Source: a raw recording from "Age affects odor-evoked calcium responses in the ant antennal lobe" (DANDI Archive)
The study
The authors image odour-evoked calcium signals in the antennal lobe of living clonal raider ants (Ooceraea biroi), asking whether odour coding differs between young, nurse-like ants (about two weeks) and older, forager-like ants (about two months). Odours are five general odorants and two alarm pheromones, at 3% or 48% in paraffin oil.

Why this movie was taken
It is one of many recordings across ants, ages and odours, not chosen for its content. Here a 61-day-old worker gets 48% 3-hexanone, a general odorant, triggered from 2.4 to 7.4 s. GCaMP6s is in Orco-positive olfactory sensory neurons, whose axons end in the glomeruli; brighter means more calcium. Right antennal lobe, two-photon; lateral up, anterior right, though the picture may be rotated or mirrored. Top row: mean of 4 planes 25-70 µm deep; bottom: 4 planes 85-130 µm deep. Left: fluorescence. Right: dF/F against the first 3 volumes (dark grey no change, brighter a rise, black a fall). 40 volumes, 1.21 s apart, 0-47.18 s; 0.385 µm per pixel. Only 8 of 33 planes are used, so some glomeruli are missed. Aligned in x and y only: depth shifts can cause flicker or mottling, and bleaching slow dimming.

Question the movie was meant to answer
Does fluorescence in the antennal lobe change around the odour pulse, and if so where, when and for how long?

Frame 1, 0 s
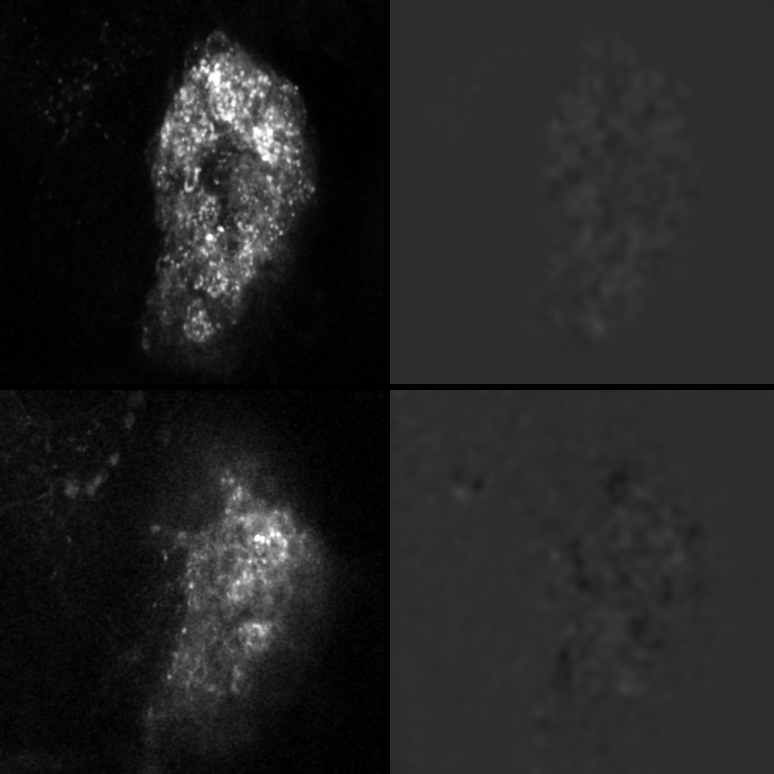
The antennal lobe is the ant's first olfactory relay, and here it is seen through the axon endings of its sensory neurons. Each Orco-positive neuron in the antenna typically pairs Orco with one odorant receptor, and neurons sharing a receptor converge on one glomerulus; clonal raider ants have about 500. Odour binding opens the receptor channel, spikes travel down the axon, and calcium enters the terminals to drive transmitter release onto projection and local neurons, which carry no GCaMP6s here. The experiment asks which terminals 3-hexanone recruits in this older worker, and for how long.

The pulse has not begun, so the terminals show resting calcium. GCaMP6s fills a tightly packed, grainy neuropil whose puncta are probably axon varicosities, some grouped into rounded, glomerulus-like clusters. The dim centre of the shallow planes is probably a core poor in sensory axons, occupied by neurites of unlabelled neurons. Resting brightness mixes calcium with sensor and axon density, so brighter clusters need not be more active. dF/F is almost flat, as expected for a volume that belongs to its own baseline; the faint patches of rise and fall in the deep planes fit slight depth shifts better than glomerular activity.

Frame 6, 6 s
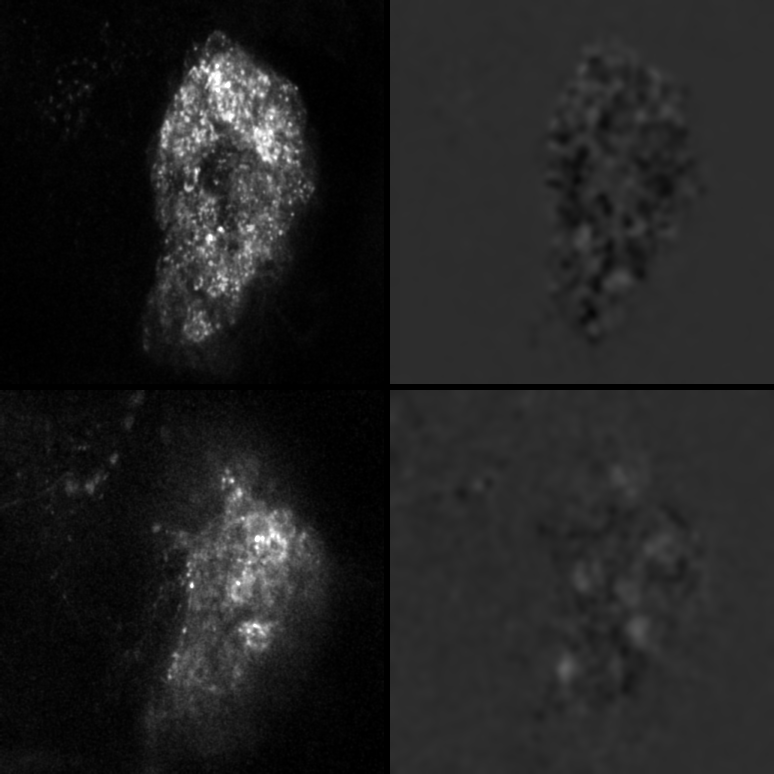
A small set of sensory terminals may be starting to respond to 3-hexanone, but any response is weak and not yet separable from tissue movement. By 6 s, about 3.6 s after the trigger, several rounded, glomerulus-sized patches of raised dF/F stand out in the deep planes, one of them over the bright cluster and another at the lobe's edge. Most sharpen only in this last volume. If they are calcium, axons carrying a few receptor types are probably firing; odour travel to the antenna and GCaMP6s's slow rise could explain the delay.

Depth shift is the main rival: the looped fibre in the shallow planes fades while puncta along the deep edge sharpen. The deep lateral tip had already risen by about 15% in the volume taken as the pulse was being triggered, too early for odour to have acted, and it has not grown since. The spreading mottled fall in the shallow planes also fits movement, perhaps with bleaching, better than inhibition, though two small shallow patches rise against it. Persistence in fixed patches would favour an odour response.

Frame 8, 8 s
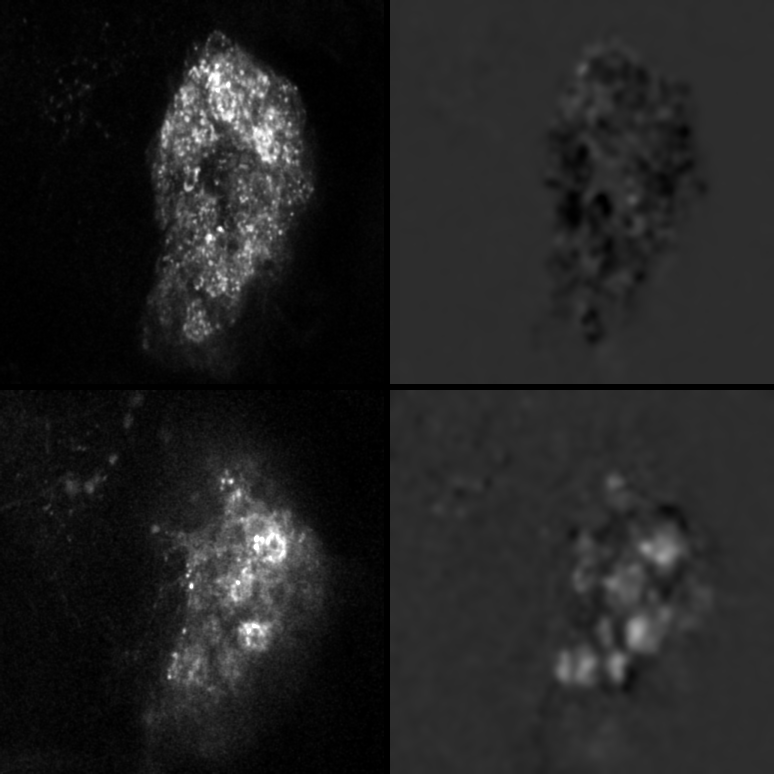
A restricted set of deep sensory terminals is now probably responding to 3-hexanone. The patches faint at 6 s strengthen in the same places at 7 s, then mostly grow larger or brighter by 8 s, about a second after the pulse closes. This build-up over whole rounded clusters favours calcium entry into axons sharing receptor types. The continued rise fits GCaMP6s lag, lingering odour or ongoing firing; this sampling cannot separate them.

Two bright deep clusters lead, and one now shows a ring around a dim core. In other Hymenoptera, sensory axons often end mainly in the glomerular rim, so the core may hold unlabelled dendrites. A group toward the medial side joins more strongly at 8 s. The lateral-tip patch instead weakens after 7 s, so it remains doubtful.

The two shallow patches have not persisted, weakening their case as responses. The shallow falls deepen, and dark crescents beside deep patches suggest tissue movement still contributes.

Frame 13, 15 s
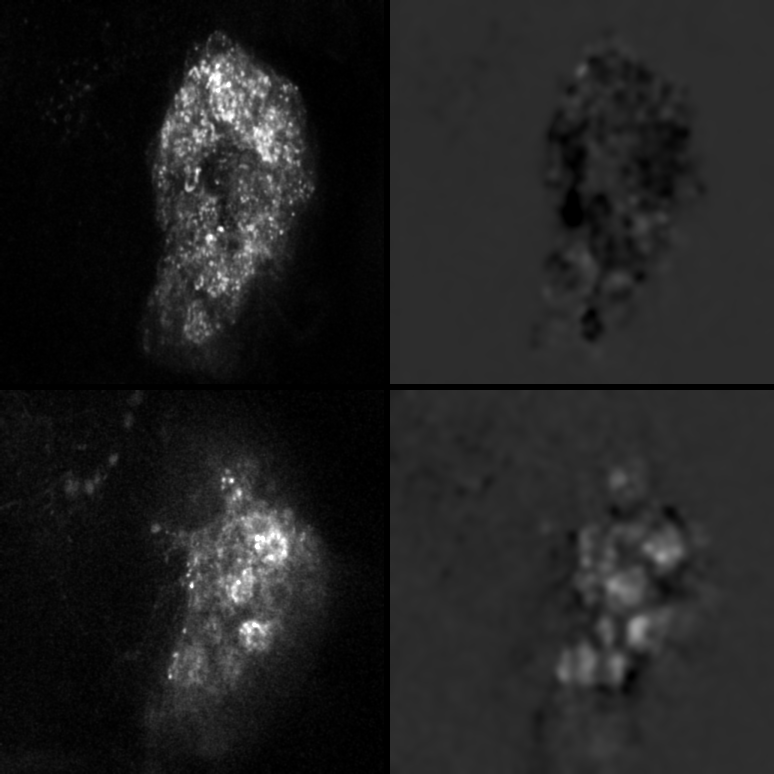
The deep sensory terminals reach their maximum at about 10-11 s, roughly three seconds after the pulse closes, with about a third of the deep neuropil more than 15% above baseline, and then clearly begin to lose calcium. Recruitment widens at 10 s: a central cluster rises sharply and, in raw fluorescence, shows as a ring by 15 s, smaller patches fill in along the posterior side, and a faint rise appears over the dim medial margin. The early clusters and the medial group stay raised in the same places, strengthening the case for calcium in a fixed set of glomeruli. By 15 s the anterior, central and compact clusters have fallen to 70-80% of their peaks, and the medial and smaller patches to about 45-70%.

GCaMP6s itself releases calcium at 1-5 per second at room temperature (PMC5138832), so sensor lag alone is unlikely to explain a fall this gradual. Lingering odour at this high concentration, continued firing or slow calcium clearance are likelier, and a lasting depth shift may add to it.

The shallow planes mostly stay below baseline, but faint patches emerge toward their medial end and peak at about 15% at 10-12 s, in step with the deep clusters. Part of this area lies above the deep medial group, so it could be a weak response, the upper part of those glomeruli, or their scattered light. The lateral-tip patch persists, but its rise at the moment of the trigger keeps it doubtful.

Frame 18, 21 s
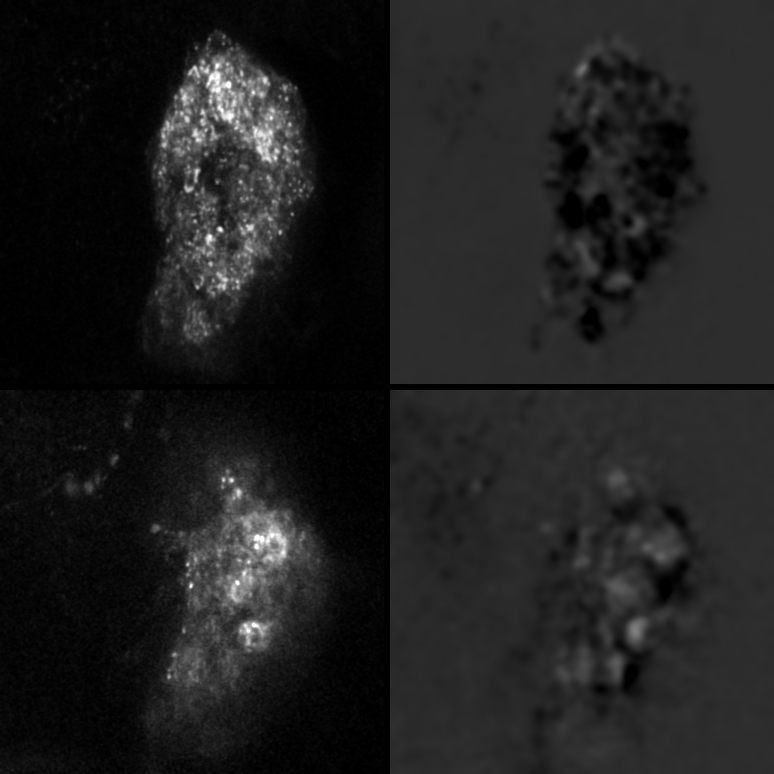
The deep sensory terminals are now losing calcium, although 13 s after the pulse closed several remain above baseline. The decline is gradual: most clusters took 5-9 s to halve and keep about a fifth to a third of their peak. The small posterior patches and the anterior arm beside the compact cluster reach baseline first, and the medial group nears it; the central cluster dims and its ring blurs in raw fluorescence. Firing is probably subsiding as odour clears and pumps remove calcium. The differences between most clusters are modest, and they shrink if the lobe-wide dimming is allowed for, so they are weak evidence that receptor types release or adapt to 3-hexanone differently.

The compact cluster between the central cluster and the medial group stays brightest, at about half its peak, but its rise is now confined to its posterior side while its anterior side is back at or below baseline. That asymmetry hints that displacement contributes to it.

The lateral-tip patch barely changes while the others decay. Together with its rise at the moment of the trigger, this favours a lasting depth shift over an odour response.

Shallow falls deepen and spread, as do the dark crescents beside deep clusters; bleaching and movement probably contribute, and may exaggerate the deep decline. The faint shallow patch above the deep medial group fades in parallel with it, roughly halving between 11 and 21 s, which fits a weak response or light from those terminals.

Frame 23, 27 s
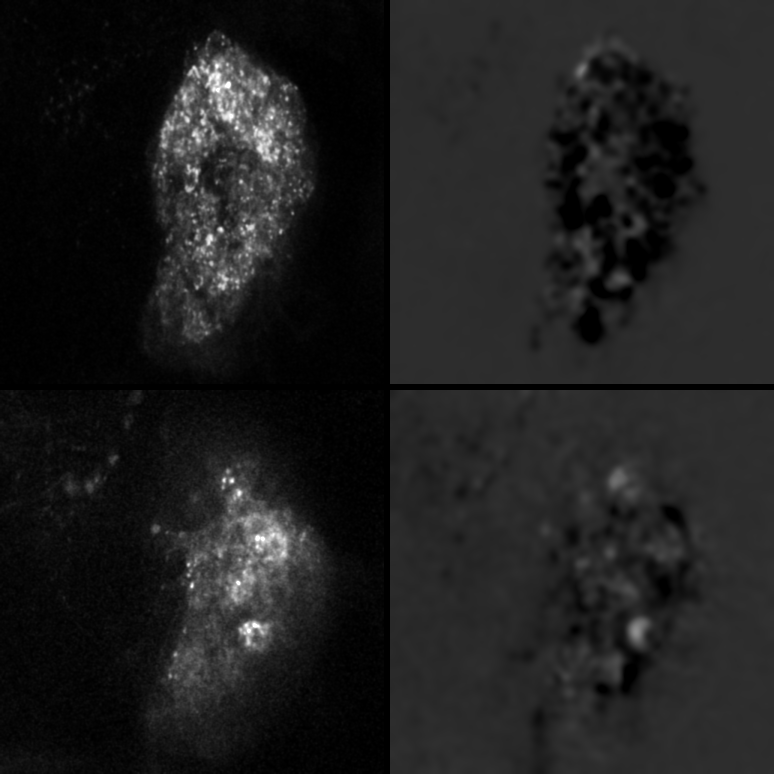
Most of the responding deep terminals are returning to resting calcium, about 19 s after the pulse closed. The large central cluster and the anterior bright cluster fade step by step to just above baseline, and the medial group leaves only faint traces. This slow, shared decay fits firing that subsides as the odour clears, with pumps removing the remaining calcium.

The compact cluster behaves differently: it brightens again to a small second peak around 23-24 s, then stays raised as a sharp crescent on one side of its ring. The doubtful lateral-tip patch doubles at the same moment, and scattered puncta posterior to the lobe, outside the glomeruli, abruptly come into view in the shallow planes, all without a new pulse. The anterior and central clusters do not join in. A one-sided rise in step with structures both at the lobe's tip and outside it points to tissue displacement rather than to a receptor type that releases odour or adapts more slowly. A residual calcium signal beneath it remains possible.

The shallow falls deepen in the same places, consistent with bleaching plus lasting displacement; no new shallow response emerges.

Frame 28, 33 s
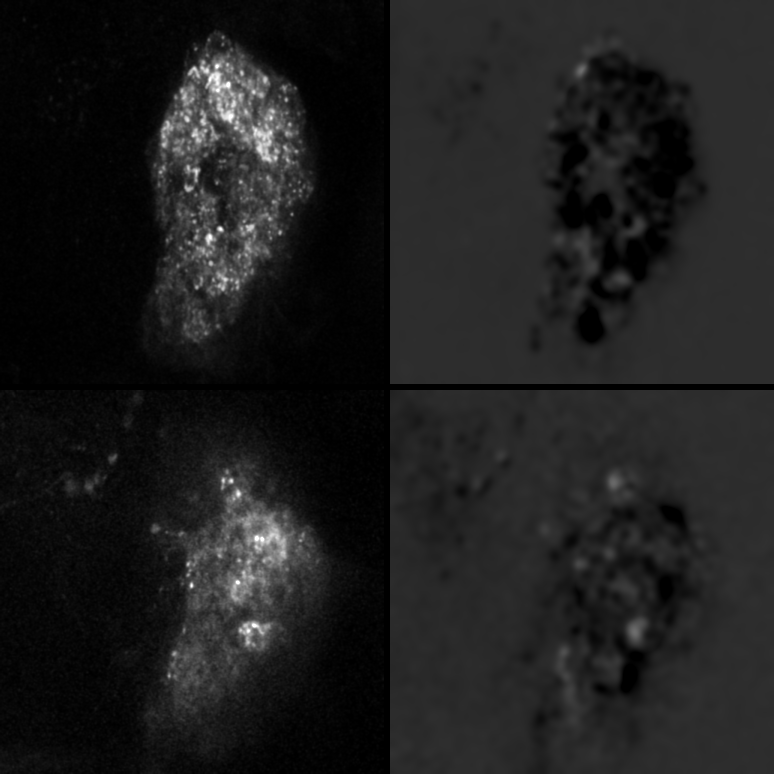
The deep sensory terminals have almost finished returning to resting calcium, about 25 s after the pulse closed. The anterior and central clusters are now barely above their surroundings, and the medial group leaves only a faint trace, so whatever firing 3-hexanone caused in them has probably ended.

The compact cluster keeps its one-sided crescent but dims gradually, and the lateral-tip patch shrinks and weakens over the same seconds. Their parallel decline supports a shared tissue shift that is partly relaxing, though residual calcium clearing from the compact cluster would look similar.

A new narrow rise appears along the posteromedial edge from about 29-30 s and persists. It traces the lobe's border and a row of edge puncta rather than filling a rounded glomerulus, and a fibre outside the lobe gains paired rises and falls. Both point to displacement, not late recruitment of another receptor type. The shallow terminals remain below baseline, with no sign of a delayed response.

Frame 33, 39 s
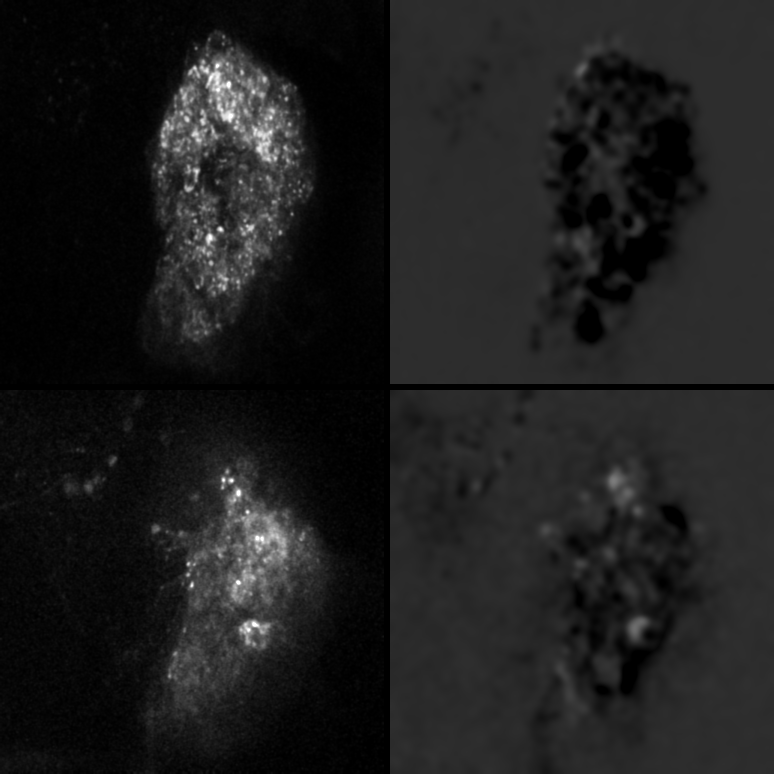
The odour-driven calcium response has now all but ended, more than 30 s after the pulse closed, and most of what still changes is probably tissue position. The central cluster's last faint rise, still visible at 34 s, sinks into the surrounding mottle by 39 s, while the anterior and medial clusters show no recovery.

The lateral-tip patch instead grows and extends along its row of puncta toward the lobe. Puncta and fine processes there and along the posterior border become clearer, while the posteromedial edge puncta blur and their rise fades. Such opposite changes fit a tilt or depth shift carrying some axons into the imaged planes and others out. The displacement is therefore not steadily relaxing, as I suggested at 33 s.

The compact cluster's crescent fluctuates and is sharp again at 39 s, beside a fall on its other side, so residual calcium remains possible but unproven. A small medial shallow patch gives way to a fall, again more like movement than inhibition.

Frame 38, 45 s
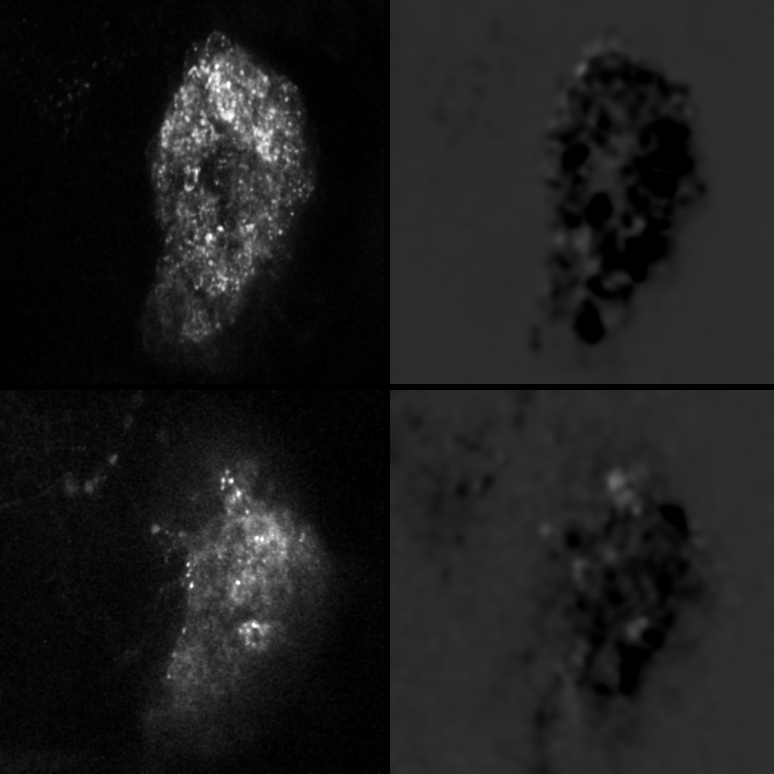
The sensory terminals are essentially back at rest: no rounded deep cluster regains a convincing rise, and no shallow response appears, nearly 38 s after the pulse closed. The ant's response to 3-hexanone in these planes was therefore one broad transient, mainly in a group of deep clusters.

The compact cluster loses much of its crescent by 41 s, partly regains it at 44 s, then weakens again while the fall on its anterior side broadens. The lateral-tip patch also dims at 41 s and returns by 44 s, just as scattered puncta posterior to the lobe sharpen again in the shallow planes at 44-45 s. This shared rebound without a new pulse, extending to structures outside the lobe, fits small depth shifts better than renewed firing, so the crescent is now poor evidence for lingering calcium, though its ring remains visible in raw fluorescence.

The posteromedial edge puncta blur and their rise fades. Tissue is probably still moving through the imaged depths. The persistent shallow falls cannot be read as inhibition, since displacement and bleaching would look similar.

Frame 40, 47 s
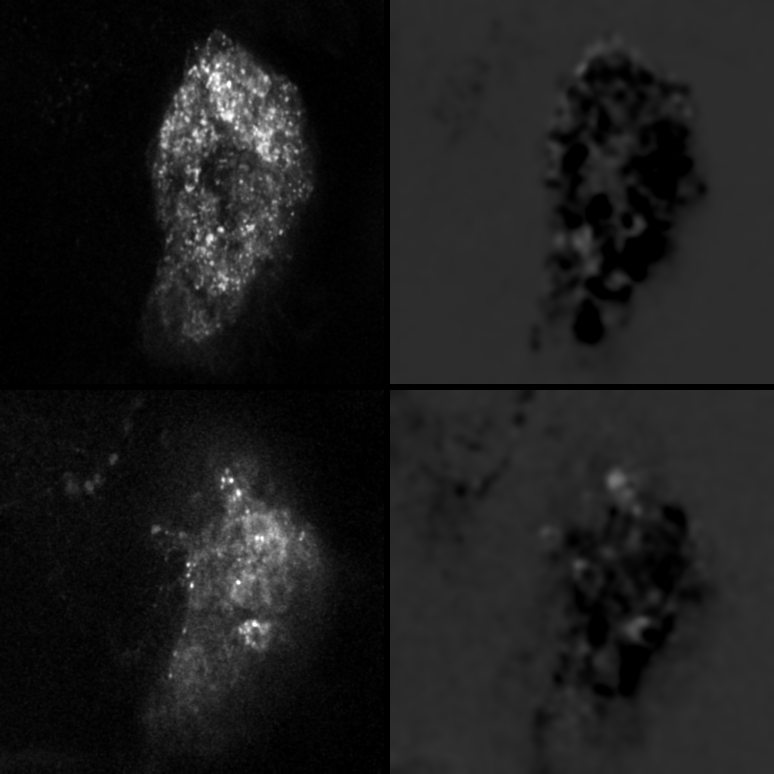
The sensory terminals stay at rest to the end of the recording, almost 40 s after the pulse closed, and the remaining changes look like tissue movement. The compact cluster's crescent sharpens slightly by 47 s, but the fall inside and anterior to it persists and a new dark patch deepens on its posterior side. Calcium entering a whole glomerulus should not produce that pairing. At the same time the scattered shallow puncta posterior to the lobe fade again, the deep fibre outside it dims into a thin fall, and a dark gap opens in the deep neuropil beside the compact cluster, as if another level had moved into the imaged planes.

Overall, 3-hexanone very probably recruited a fixed set of about ten deep patches, rising from about 6 s, peaking near 10-11 s, losing half their signal over the next 5-9 s in most cases and mostly fading by 27-33 s. A second recording of the same ant with the same odour shows nearly the same map and timing, which movement alone would hardly reproduce. Movement still shapes the lateral tip and the compact crescent, and glomeruli in unsampled planes may also have responded.

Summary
In the ant's first olfactory relay, sensory neurons sharing a receptor typically send their axons to one glomerulus, and firing lets calcium into their terminals, which GCaMP6s reports. Before the pulse the terminals were at rest. Raised patches became discernible in the deep planes at about 6 s and strengthened by 8 s over several rounded clusters: anterior, central, compact and a medial group. The response peaked near 10-11 s, after the pulse had closed, at roughly 45-65% in the main clusters, with about a third of the deep neuropil more than 15% above baseline. It was already 20-50% lower by 15 s, halved over 5-9 s in most clusters, and was mostly gone by 27-33 s. Lingering odour, continued firing or slow calcium clearance could explain the tail.

Shallow fluorescence fell progressively, by about 20% at the end, probably through bleaching and displacement rather than inhibition. Against that fall, faint shallow patches toward the medial end rose by about 15% at 10-12 s and faded with the deep clusters. From about 18-21 s, a one-sided crescent on the compact cluster, and later edge puncta and paired rises and falls, increasingly pointed to tissue movement, which dominated the changes by 39-47 s.

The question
The movie answers the question fairly well. Fluorescence rises with the odour in about ten deep, mostly glomerulus-sized patches: compared with 0 s, the 8 s frame shows whole rounded patches, which are largest at 10-11 s and mostly gone by 27-33 s. The response therefore lasted up to 20-25 s, far beyond the 5 s pulse. A second 3-hexanone trial on the same ant gives nearly the same map and peak time, and 48% ethylpyrazine in that ant strongly raises only the anterior cluster, so the pattern is odour-specific rather than a movement pattern. Onset is known only to within a few volumes, because the first rises were faint and mixed with movement. The lateral-tip patch rose as the pulse was triggered, persists at 39 and 47 s, and also rises early with ethylpyrazine, so it is not good evidence of a response. Without an odour-free trial or the missing planes, neither the exact number of glomeruli nor the movement-free amplitude can be given.

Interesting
1. Calcium outlasted the pulse by many seconds. Under ethylpyrazine the same anterior terminals peak later and stay high for more than 20 s, so the length of the response depends on the odour and not only on the sensor or calcium pumps. The long tail is fairly secure. Differences between clusters are less so: they are modest, shrink when the lobe-wide dimming is allowed for, and are not clearly ranked the same way in the repeat. Recording odour concentration with a photoionisation detector, repeating at 3% and tracking glomeruli in all 33 planes would test this.

2. Some deep clusters formed rings around dim cores, clearest at 8 s; the compact one still does at 47 s. Sensory axons may end mainly in the glomerular rim, as in other Hymenoptera. Confidence is moderate, since averaging planes could distort the shape. Labelling sensory axons and projection-neuron dendrites together would show it.

3. Strong responses were confined to the deep planes, and several clusters lay close together; the weak shallow rises recur in the repeat, and may be the upper parts of the same glomeruli or their scattered light. Two other older ants given 3-hexanone also respond mainly in deep planes, with similar peak times. Receptors tuned to 3-hexanone may map to a deep region of the lobe. Confidence is moderate, with only 8 planes. Trials with chemically related ketones, registered in three dimensions across ants, would test it.

